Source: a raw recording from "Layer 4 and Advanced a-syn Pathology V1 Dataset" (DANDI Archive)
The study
Alpha-synuclein preformed fibrils, which seed Lewy-like aggregates, were injected into mouse primary visual cortex (V1), and neuronal calcium was imaged there in living mice months later. The file does not say whether this mouse received fibrils or was a control.

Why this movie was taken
It is one of many recordings made to follow V1 activity at a late stage, here 13 months after injection, in live Thy1-jRGECO1a mouse 1222. Two-photon imaging of jRGECO1a, a red calcium indicator in excitatory neurons; it brightens when they fire and does not label aggregates. The run is labelled DG, read as drifting gratings; stimulus times are not stored. Left: fluorescence, fixed contrast. Right: same field, rise above each pixel's 30th percentile in this clip, 0% (black) to +22% (white); fine speckle is noise and embossed edges are tissue motion. The clip is 59.6 s, 150 frames about 0.4 s apart, each averaging 4 raw frames (raw frames 426-1025 of 1500, 10 Hz), so brief events are blurred. Frames were rigidly aligned (largest shift 2 px) and smoothed in time and space; bleaching was not corrected. Scale not recorded; the picture may be rotated or mirrored. The clip was not chosen for its content and may be uneventful.

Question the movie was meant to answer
Do cells or the wider field change in brightness during the run, and if so where, when and for how long?

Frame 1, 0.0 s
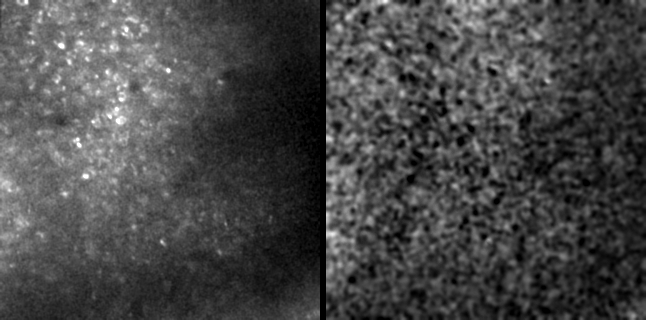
This is primary visual cortex of a living mouse, where Thy1-driven jRGECO1a reports calcium in excitatory neurons and the surrounding neuropil, the felt of their dendrites and axons. When such a neuron fires, voltage-gated channels admit calcium and the indicator brightens within tens of milliseconds, then fades over roughly a second or less. In healthy V1, drifting gratings drive subsets of cells tuned to orientation and direction, while arousal and locomotion shift the whole population together. The recording asks how this activity looks 13 months after injection; in other work, alpha-synuclein aggregates disturb synapses and firing, but this mouse's treatment is unknown.

At this moment the network shows no clear firing by single cells. A few somata appear as rings, because the indicator is sparse in the nucleus, and dark gaps among them are probably vessels. Many of the brightest specks in this well-labelled region are only about half as wide as those rings, so they are probably parts of cells rather than whole somata. They need not mean activity: jRGECO1a collects in lysosomes in Thy1 mice (PMC6181368), and lysosomal age pigment is common in neurons of old mouse cortex (PMC10067636). The rise map shows a patchy, modest elevation, stronger in tissue flanking the main cluster than within it. That could be shared neuropil activity, but early-clip brightness before bleaching, or slight focus drift, would look similar. The dim flank is too weakly lit or labelled to judge.

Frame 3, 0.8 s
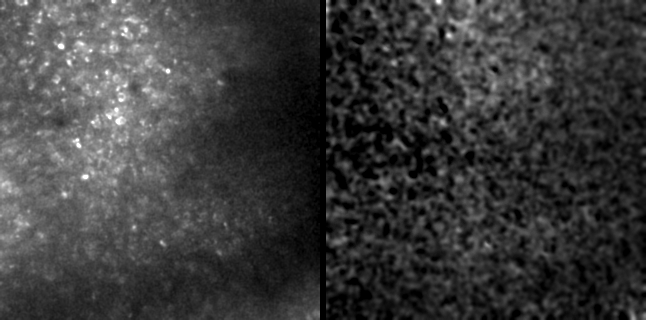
The shared calcium signal appears to be subsiding across the well-labelled cortex. Between 0 and 0.8 s, the diffuse elevation falls step by step, most strongly within the soma cluster and the neuropil on its outer side, while tissue bordering the dim flank keeps a modest rise. A drop over many cells and the felt between them suggests the tail of a population event: synaptic drive wanes, pumps and exchangers clear calcium, and jRGECO1a releases it and dims. The timing fits the indicator's decay.

Such a fast, uneven fall weakens the earlier suggestion of bleaching, because imaging had already run for over 40 s and bleaching should be slower. A small axial shift or tilt of the brain could still produce this gradient, so the neuronal reading is only probable.

No soma fires convincingly. A few pinpoint rises near bright cells at the cluster's edge are brief and could be motion. The somata's steady brightness barely changes, consistent with mostly resting signal.

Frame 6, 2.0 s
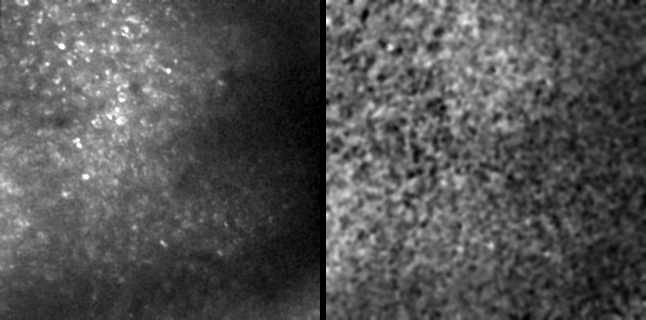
The cortical network is probably entering a new bout of shared activity. Between 0.8 and 1.2 s the signal stays low, then over the next 0.8 s jRGECO1a brightens almost everywhere in the labelled tissue, to roughly 10% above baseline. The rise is strongest in neuropil on the cluster's outer side, which had dimmed most, and weaker in the central soma cluster and the dim flank, where background may dilute it. Many dendrites and axons gaining calcium together would give this diffuse signal, driven by a grating or by a change in arousal; without stimulus times these cannot be separated.

No individual soma clearly outshines its surroundings, so any spiking is spread thinly or lies outside this plane. The rebound argues against bleaching as the main cause of the earlier fall. Axial brain movement remains a rival: edge patterns around the bright cells change during the rise, suggesting that the tissue also shifted slightly.

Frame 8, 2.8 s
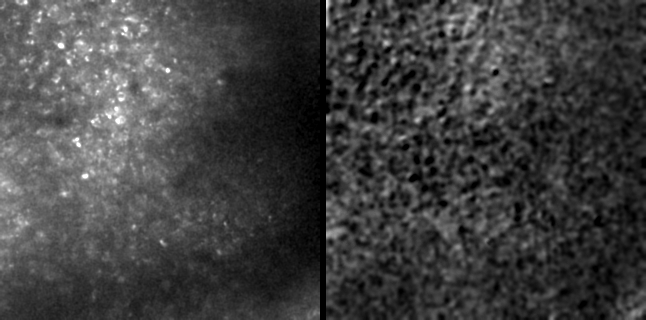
The shared calcium rise is already fading, so the new bout called at 2.0 s now looks like a brief swell rather than sustained activity. jRGECO1a dims modestly by 2.4 s, then more sharply by 2.8 s, when the elevation is roughly half its 2.0 s level across most labelled tissue. Neuropil between the soma cluster and the dim flank keeps more of its rise. If the signal is neuronal, synaptic drive has dropped and dendrites and axons are clearing calcium; a fall over 0.4-0.8 s suits this indicator.

Tissue movement is now a stronger rival. Somata in the cluster gain paired bright and dark edges, and a faint line and a smooth wedge appear in the rise map, probably vessel or tissue borders shifting through focus. In other work, locomotion both moves the brain and raises V1 activity, so both causes could act together. No soma shows a convincing transient of its own.

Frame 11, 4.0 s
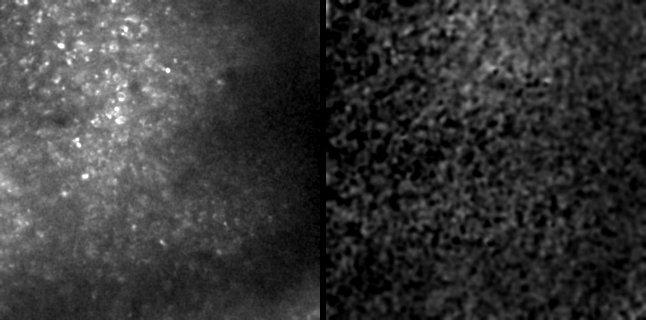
The cortical network has settled back close to its resting calcium level, ending the swell that began after 1.2 s and lasted roughly two seconds. jRGECO1a dims most between 2.8 and 3.2 s and a little more by 3.6 s, then barely changes. This slowing decline fits neurons and neuropil clearing calcium after shared drive has stopped. The outer neuropil and soma cluster fall lowest, as they did at 0.8 s.

The paired edges around somata and the smooth wedge weaken over the same interval, but the tissue does not return with the calcium signal. It is still displaced by almost as much at 3.6 s as at 2.8 s, although the diffuse signal has already bottomed out. Sideways movement therefore does not explain this decay, which strengthens the neuronal reading; a small focus shift is harder to exclude.

Tissue between the cluster and the dim flank still keeps a faint rise. It has outlasted both dips, too long for leftover calcium from one brief burst, so a slow baseline or focus offset, or sustained local activity, is more likely. No soma fires distinctly.

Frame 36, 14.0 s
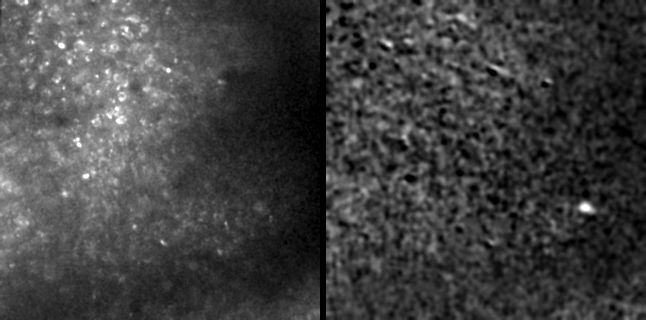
The cortical population first produces its strongest shared swell so far, and then individual excitatory neurons show convincing transients of their own. Diffuse jRGECO1a climbs between 5.2 and 6.0 s, by about 12 points in outer neuropil, and is back down by 7.2 s. A spot at the tissue's outer edge brightens with it from 6.0 to 6.8 s, probably a cell or process recruited by the same drive, and a thin streak lights in the cluster.

One soma-sized spot in the outer part of the cluster is bright at 10.0-10.4 s and almost gone by 11.2 s, riding on a weaker swell that peaks at 10.0 s. A second, in the sparsely labelled tissue bordering the dim flank, is visible by 12.8 s and strongest at 13.6-14.0 s, where jRGECO1a also reveals a faint round soma. Neither has the paired dark edge expected from movement. Growth over about a second, slower than the indicator's rise, suggests repeated spiking, possibly to a preferred grating.

The shared signal is lowest near 12.0-12.4 s, then partly recovers by 14.0 s. The second neuron brightens before most of that recovery, so its activity is probably not just the population swell. The tissue moves again after 12.8 s, but this neuron was already rising.

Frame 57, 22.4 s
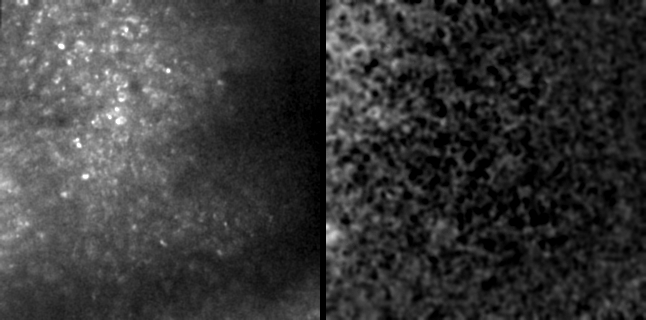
The cortical population alternates between quiet spells and shared swells, and single neurons stand out within the swells. The second neuron noted at 14.0 s decays over about two seconds and is dark by 18.4 s. The shared calcium signal is low from 15.6 to 17.2 s and surges to a peak at 18.0 s. It falls to its lowest level near 20 s, climbs steeply between 20.8 and 22.0 s, and is fading by 22.4 s, with outer neuropil staying highest.

One soma in the outer cluster brightens at 18.0-18.4 s, is quiet from 18.8 to 20.8 s, and brightens again by 22.0 s, leaving a faint ring at 22.4 s. A ring fits cytoplasmic jRGECO1a around a dark nucleus. It lies within one soma's width of the neuron bright at 10.0 s, so the same cell, or one touching it, has probably fired in three swells, perhaps driven by shared input. A neighbour brightens only at 22.0 s. The spot at the tissue's outer edge is very bright at 18.0-18.8 s and weaker at 22.0-22.4 s. It sits fully inside the field, so movement into view is unlikely.

Faint displaced borders show at the trough and little at the peak, so sharp edges do not simply track brightness. This favours a neuronal contribution, but a smooth focus change remains possible.

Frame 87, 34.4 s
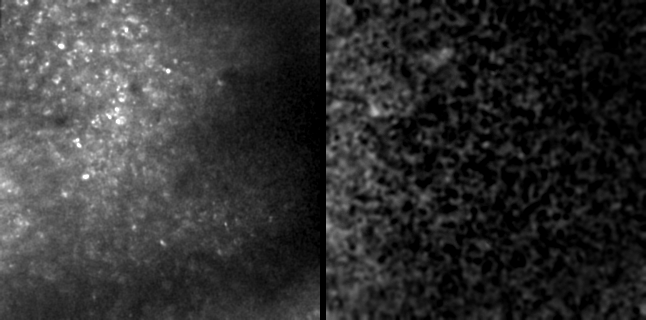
The cortical population swells three times between quiet spells, once broadly and twice briefly, with local sources active inside the swells. Diffuse jRGECO1a is raised from about 24.4 to 27.2 s in a long, shallow swell, falls quiet by 28.8 s and peaks again at 30.0 s. It drops abruptly from 30.4 to 30.8 s, stays low through 33.2 s apart from a slight rise around 32.0 s in outer tissue, then climbs to a peak at 34.0 s and eases by 34.4 s. The two brief swells are weaker than the one at 22.0 s and concentrate in the outer labelled tissue.

At 34.0-34.4 s, a spot brightens close to where the faint ring lay at 22.4 s, so the same neuron has probably fired again. A streak in the soma cluster brightens at 30.0 s and returns at 34.0 s as a broader, elongated patch, close to where one lit at 6.0 s. Its shape suggests dendrites or a cell below focus, recruited repeatedly by shared input. The outer-edge spot brightens moderately at 26.4 and 30.0 s but hardly at 34.0 s, so it does not follow every swell equally.

Fine structure in the cluster changes by only a few per cent as the diffuse signal rises and falls, which gives little support to a large focus change. Slow bleaching could contribute to the declining baseline.

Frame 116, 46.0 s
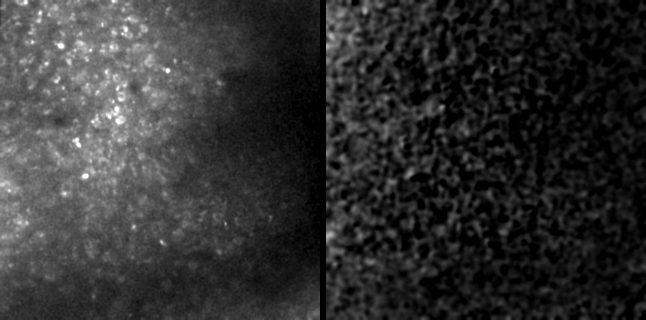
The cortical population keeps swelling about every four seconds: after the 34 s event fades, diffuse jRGECO1a peaks at 38.0 s and again at 42.0 s, and is rising to a smaller peak at 46.0 s. The 38.0 and 42.0 s swells are similar in size, about 8-9 points in outer neuropil, and each is over within about 1.6 s of its peak. A minor rise at 44.0 s falls midway between two swells. Such regular timing suggests an external rhythm such as repeated gratings, and the midway rise could be a weak response to another phase of the cycle. Rhythmic brain movement is less likely, because the tissue's sideways position does not track these swells.

The 42.0 s swell includes local sources: two soma-sized spots in the outer cluster and one at the tissue's outer edge. One cluster spot coincides with the neuron active at 34.0 s, so that cell has probably fired again. It and the edge spot remain bright at 42.4 s while the other cluster spot fades, and all are gone by 43.2 s. The 38.0 s swell recruits the edge spot moderately but no cluster soma clearly, so shared drive alone does not decide which cells fire. The edge spot begins to return at 46.0 s.

Small marks persist beside bright cells during the troughs, which suggests slight displacement rather than firing. The very dark troughs may include slow bleaching.

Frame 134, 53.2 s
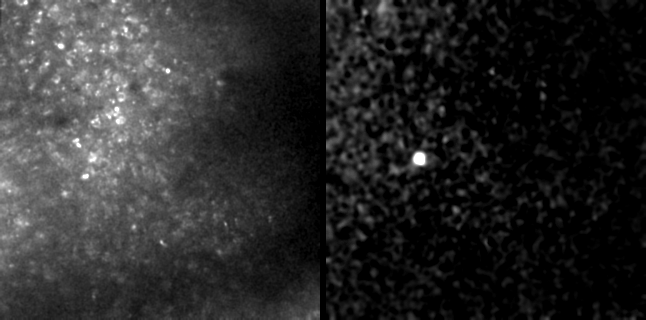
One excitatory neuron at the inner end of the soma cluster fires strongly while the surrounding network stays quiet, the clearest single-cell event so far. Its jRGECO1a signal is faint at 51.6 s, bright by 52.0 s and still at the top of the display range at 52.8-53.2 s, and its soma now also stands out in the fluorescence itself. A signal that stays high for over a second, rather than decaying as after one brief burst, suggests repeated spiking that keeps calcium entry ahead of clearance. A grating near its preferred orientation could drive this, but so could spontaneous firing.

The shared signal swells weakly near 50.4 s, is low from 51.2 to 52.0 s, and only partly returns in the outer tissue by 53.2 s, so this neuron leads rather than follows the population. Neighbouring somata stay steady and no dark edge accompanies it, making movement an unlikely cause. The small marks near other bright somata probably still reflect displacement.

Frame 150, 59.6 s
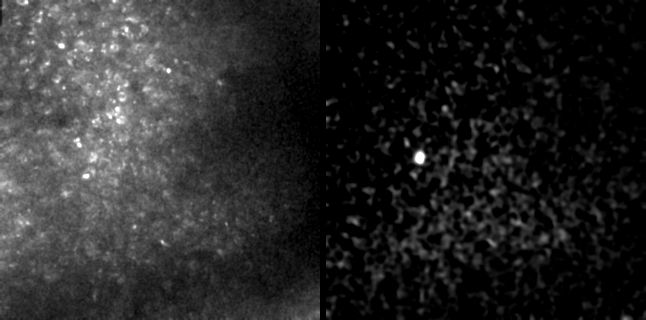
The lone active neuron holds its calcium high to the end of the clip, while the network around it makes only weak swells. Its jRGECO1a signal stays at the rise map's ceiling in every frame examined from 55.6 to 59.6 s, making the elevation over seven seconds long, far beyond one burst's decay. Sustained firing is the likeliest cause, but impaired calcium clearance in a stressed cell is possible. The fluorescence, which is far less clipped, shows a plateau about 45% above the earlier level until 56.0 s and then a gentle fall to about 35%, with no dip or surge at the swells. The narrowing bright area by 59.2-59.6 s fits that slow fall in calcium. This duration weakens my earlier suggestion of one brief grating response. A faint halo beside the soma at 56.8-58.4 s may be proximal dendrites or out-of-focus glow.

The shared signal is weakly raised from 53.2 to 54.4 s, when the outer-edge spot also brightens, and the outer neuropil's rise is gone by 55.6 s and returns only weakly at 57.6-58.4 s. By 59.2-59.6 s, only tissue toward the dim flank is raised while the cluster is low. That reversed gradient, with slight displacement, probably reflects tilt or focus drift more than a population response.

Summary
In V1, excitatory neurons admit calcium when they spike and then clear it; jRGECO1a follows this in somata and more diffusely in neuropil. Over the whole clip the shared signal rises every 4.0 s, near 2, 6, 10, 14, 18, 22, 26, 30, 34, 38, 42, 46, 50, 54 and faintly 58 s, with minor bumps midway at 32 and 44 s. Such regularity fits repeated grating-driven input better than wandering arousal. Most swells last roughly 1-2 s, though that near 26 s is broader; the largest are at 6, 18 and 22 s, and they weaken late, through adaptation, bleaching or focus drift.

Few cells stand out. An outer-cluster soma is bright at 10.0-10.4 s, and spots at the same place, probably the same neuron, return near 18, 22, 34 and 42 s. A neuron near the dim flank is strong at 13.6-14.0 s. A neuron at the cluster's inner end turns on near 51.6 s and stays high to 59.6 s. Most bright specks stay steady and are only about half as wide as the firing somata, so many are probably lysosomal indicator or age pigment. Slight tissue movement recurs throughout.

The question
Partly answered. Cells do change: the neuron bordering the dim flank is clear at 14.0 s and visible from about 12.8 to 15.2 s, and the inner-cluster neuron stays high for about eight seconds, roughly 35-45% above its earlier level, as the 59.6 s frame shows. The wider field also changes in 1-2 s swells every 4 s. In outer neuropil they reach about 12 points at 6.0 s and 8 points at 2.0 s, with smaller synchronous rises in the cluster and even the dim flank. Gratings are the likeliest cause. Sideways movement does not track the swells, fine structure barely changes with them, and this mouse shows the same 4.0 s rhythm in a run two months earlier; two other mice examined show no comparable rhythm. It stays unproven because stimulus times are absent and small focus changes cannot be ruled out. Nothing here shows an effect of alpha-synuclein.

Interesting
1. The outer-edge spot varies from swell to swell: very strong near 6.4 and 18.4 s and strong near 42 s, moderate near 26, 30, 38, 46, 50 and 54 s, but weak near 10 and 34 s. A tuned cell or neurite may prefer certain gratings. Confidence is low to moderate: it lies inside the field, so movement into view is unlikely, but few cycles are seen. Aligning to grating direction over repeats would test this.

2. The inner-cluster neuron stays high through the 54 and 58 s swells without following them, so it appears detached from the shared rhythm. It could be firing persistently or clearing calcium poorly. I am confident of the elevation, not its cause. The remaining raw frames, cell-attached recording and later aggregate staining would help.

3. The 4 s rhythm is clearer in neuropil than in somata, suggesting shared input with sparse local spiking. In other work, neuropil in mouse V1 answers drifting gratings more reliably than neighbouring somata (PMC5519560). Confidence is moderate; even screen light leak is unlikely because the swell is several times larger in outer tissue than in the dim flank. Blank-screen runs, a calcium-insensitive marker and stimulus times would separate the causes.

